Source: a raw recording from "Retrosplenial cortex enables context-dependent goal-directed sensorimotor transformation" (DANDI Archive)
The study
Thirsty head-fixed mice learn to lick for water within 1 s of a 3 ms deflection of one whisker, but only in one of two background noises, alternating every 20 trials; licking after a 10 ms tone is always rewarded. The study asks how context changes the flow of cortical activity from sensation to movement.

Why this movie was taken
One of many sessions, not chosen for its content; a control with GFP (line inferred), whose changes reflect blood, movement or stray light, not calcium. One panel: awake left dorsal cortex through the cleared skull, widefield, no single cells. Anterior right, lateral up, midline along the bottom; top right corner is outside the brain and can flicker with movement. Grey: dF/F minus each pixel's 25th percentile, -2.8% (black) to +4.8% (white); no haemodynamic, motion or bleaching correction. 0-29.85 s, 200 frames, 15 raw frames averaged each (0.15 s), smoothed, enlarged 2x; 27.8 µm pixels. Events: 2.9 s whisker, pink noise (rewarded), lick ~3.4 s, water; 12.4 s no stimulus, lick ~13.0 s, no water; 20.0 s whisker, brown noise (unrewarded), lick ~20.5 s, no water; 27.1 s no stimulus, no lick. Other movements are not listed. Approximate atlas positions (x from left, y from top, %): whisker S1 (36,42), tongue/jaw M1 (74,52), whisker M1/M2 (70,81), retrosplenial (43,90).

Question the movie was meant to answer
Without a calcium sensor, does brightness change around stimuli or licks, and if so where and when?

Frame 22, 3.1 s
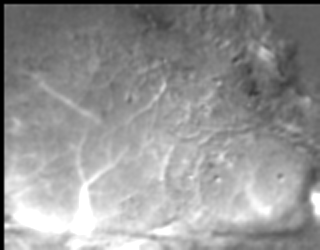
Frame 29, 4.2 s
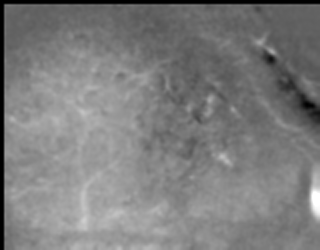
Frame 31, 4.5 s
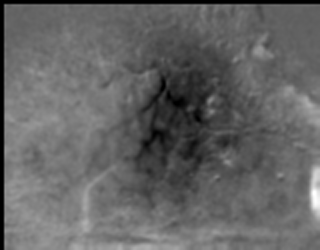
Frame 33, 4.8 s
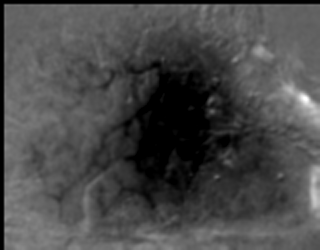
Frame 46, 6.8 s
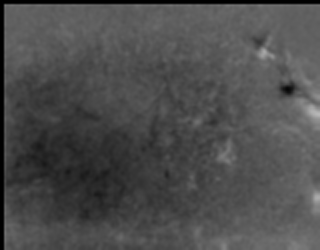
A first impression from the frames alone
In both whisker trials, a movement-like medial step starts about 0.1-0.2 s after the deflection and about 0.3 s before the detected lick. Seen: the medial brightening and paired edges are present by 3.1 s (deflection 2.9 s, lick about 3.4 s) and by 20.1 s (deflection 20.0 s, lick about 20.5 s). In the no-stimulus trial the same pattern appears at 13.1 s, about with the lick (13.0 s). Inference: the deflection may trigger a postural or facial movement before the tongue reaches the sensor, so lick time is a late marker of action. A calcium recording made this way could carry a several-percent, non-neuronal signal in the window used to read sensation becoming movement. There are only two whisker trials and one spontaneous lick.

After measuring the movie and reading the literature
Midline brightening before lick contact without calcium sensor
In three mice whose brains carry a protein inferred not to sense calcium, a patch along the brain's midline brightened by about 2-4% before the detected lick in 8 of 10 lick trials, so a non-calcium signal, probably but not proven to come from body movement, can precede the recorded action.

What could not be tested comes first: no video or raw frames were available, so movement as the cause is inferred.

The mouse carries GFP (line inferred), so brightness should not report calcium. After both whisker deflections in the film the midline region brightens by about 3%. In the first trial the bin ending about 0.10 s after deflection is unchanged (+0.12%, baseline sd 0.16), then +1.59 and +3.44%; in the second, -0.07, +0.97 and +2.90%. Half-rise is about 0.2 s after deflection and 0.3 s before the listed lick in 2 of 2; in the one spontaneous trial it is 0.1 s after the lick.

Across four GFP films with licks, from three mice, the step precedes the lick in 8 of 10 lick trials, follows it in one and is missing in one. It follows none of six cues without lick, though two of those have falling baselines. It is not a whisker response: in the same mouse two tones give the same map. It is not strictly cue-locked: one PB193 step comes 0.71 s after the tone. Nor is it lick-specific: PB194 has five strong matches with no listed cue. The GCaMP mouse shows almost nothing similar.

Two details change the first description. Paired edges, which mark sideways displacement, are weak at the step and grow later in 5 of 6 lick trials of PB201. The forked vein does not show bright and dark sides; in 6 of 6 it exceeds its flanks by 1.2-2.1%. Less blood would do this, and so would axial motion or added light; these were not separated. The strip below the midline brightens as much, so the signal is not specific to retrosplenial cortex. Frame averaging limits timing to about 0.15 s, and division by a low baseline may exaggerate dim midline pixels, but neither creates the step.

The likeliest cause is movement that begins before the tongue arrives. The source paper gives jaw opening at 103 ms and spout contact at 370-418 ms, so late contact is not new. It reports no sensory-evoked pattern in GFP mice and focuses on the first 120 ms; these bins cannot test that window closely. A medial signal between there and the lick deserves caution.

The nearest work is midline and frontal positive signals in tdTomato mice in a similar task (PMC8285666). Early haemoglobin loss in midline draining veins at running onset (PMC11931294) and GFP brightening at locomotion onset (PMC12119086) are also close. Only the single-trial, pre-contact timing and the vein's part remain as new, the latter measured in one mouse. Full-rate frames aligned to jaw and body video would decide the cause.

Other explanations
1. Direct effect of the deflection (coil, vibration, sensory response): about 3%. Two tones and a spontaneous lick in PB201 give the same map; 0 of 3 unlicked PB193 deflections do (one on a falling baseline); S1 changes less than medial cortex in 9 of 9 steps.
2. Neurovascular response to local activity as main cause: about 7%. About 0.2 s looks too fast and the sign is brightening (inference; no second wavelength).
3. Sideways image shift as sole cause: about 10%. Edges show displacement, but they peak later than the medial step in 5 of 6 PB201 trials and the vein has no dark partner in 6 of 6. Rigid shift itself could not be measured from dF/F.
4. Axial motion or added light versus less blood: not separable here. Added light gives larger dF/F in dark vessels and could mimic vein emptying; this is a variant of the best explanation if movement causes it.
5. Timing: about 5% that late lick detection or rounding alone makes the lead. Rounding (0.1 s) and binning (0.15 s) are smaller than the 0.25-0.31 s lead in five PB201 cued trials, but comparable to the 0.14 s lead in PB194 and the 0.10 s lag in the spontaneous trial.

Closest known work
Nearest: PMC8285666 (opened, passages): whisker-to-lick task with a calcium-insensitive tdTomato control; "some positive intrinsic optical signals" in midline and frontal regions, smaller than in RCaMP. Same place and sign; differs in fluorophore, delayed task and averaging; no single-trial lead over lick or vein detail in the passages read.
PMC13313688 (opened): source paper; jaw-before-contact timing the same; no GFP step described in passages read.
PMC11931294 (opened): early haemoglobin fall in large midline draining and meningeal veins at locomotion onset, with narrowing. Same vessel class, consistent sign; differs in running, seconds scale, absorption imaging.
PMC12119086 (opened): GFP brightens about 1% at locomotion onset in two-photon, similar in widefield; names licking and chewing as movers of the brain. Differs in task and timing.
PMC13326863 (opened): tones evoke whisking at 67-100 ms with whole-body twitches; no GFP widefield.
PMC4181491 (abstract only): dural vessels constrict during locomotion.
Left as new: only single-trial pre-contact timing in a GFP lick task, and the vein's part in it (one mouse measured).

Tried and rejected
Edge maps: frame 22 and frame 26 correlate 0.81, so two separate movements are not shown; only the time course differs. Exclusive lick-locking rejected: uncued template matches in PB194 (five with score at least 0.98), weaker in PB193, and weak in the main movie (16.65 s score 0.39, 24.90 s score 0.38). The same detector missed the slow PB193 tone step, so its misses are not proof of absence. Strict cue-locking rejected: PB193 tone (0.71 s) and the spontaneous trial. Not run: rigid-shift measurement and video alignment (only dF/F clips available), vein contrast in PB193 and PB194. Searches for abdomen-driven brain motion, fast venous compression and licking motion found nothing closer; a last search was refused, so the literature check is incomplete.
Processing: the 15-frame average blurs onset by up to 0.15 s but cannot create a 3% step; subtracting a fixed percentile only offsets each pixel; dividing by a low F0 can exaggerate dim midline and vessel pixels, so the location of the maximum is less secure than its timing. The short excerpts (two for PB201) limit counts.

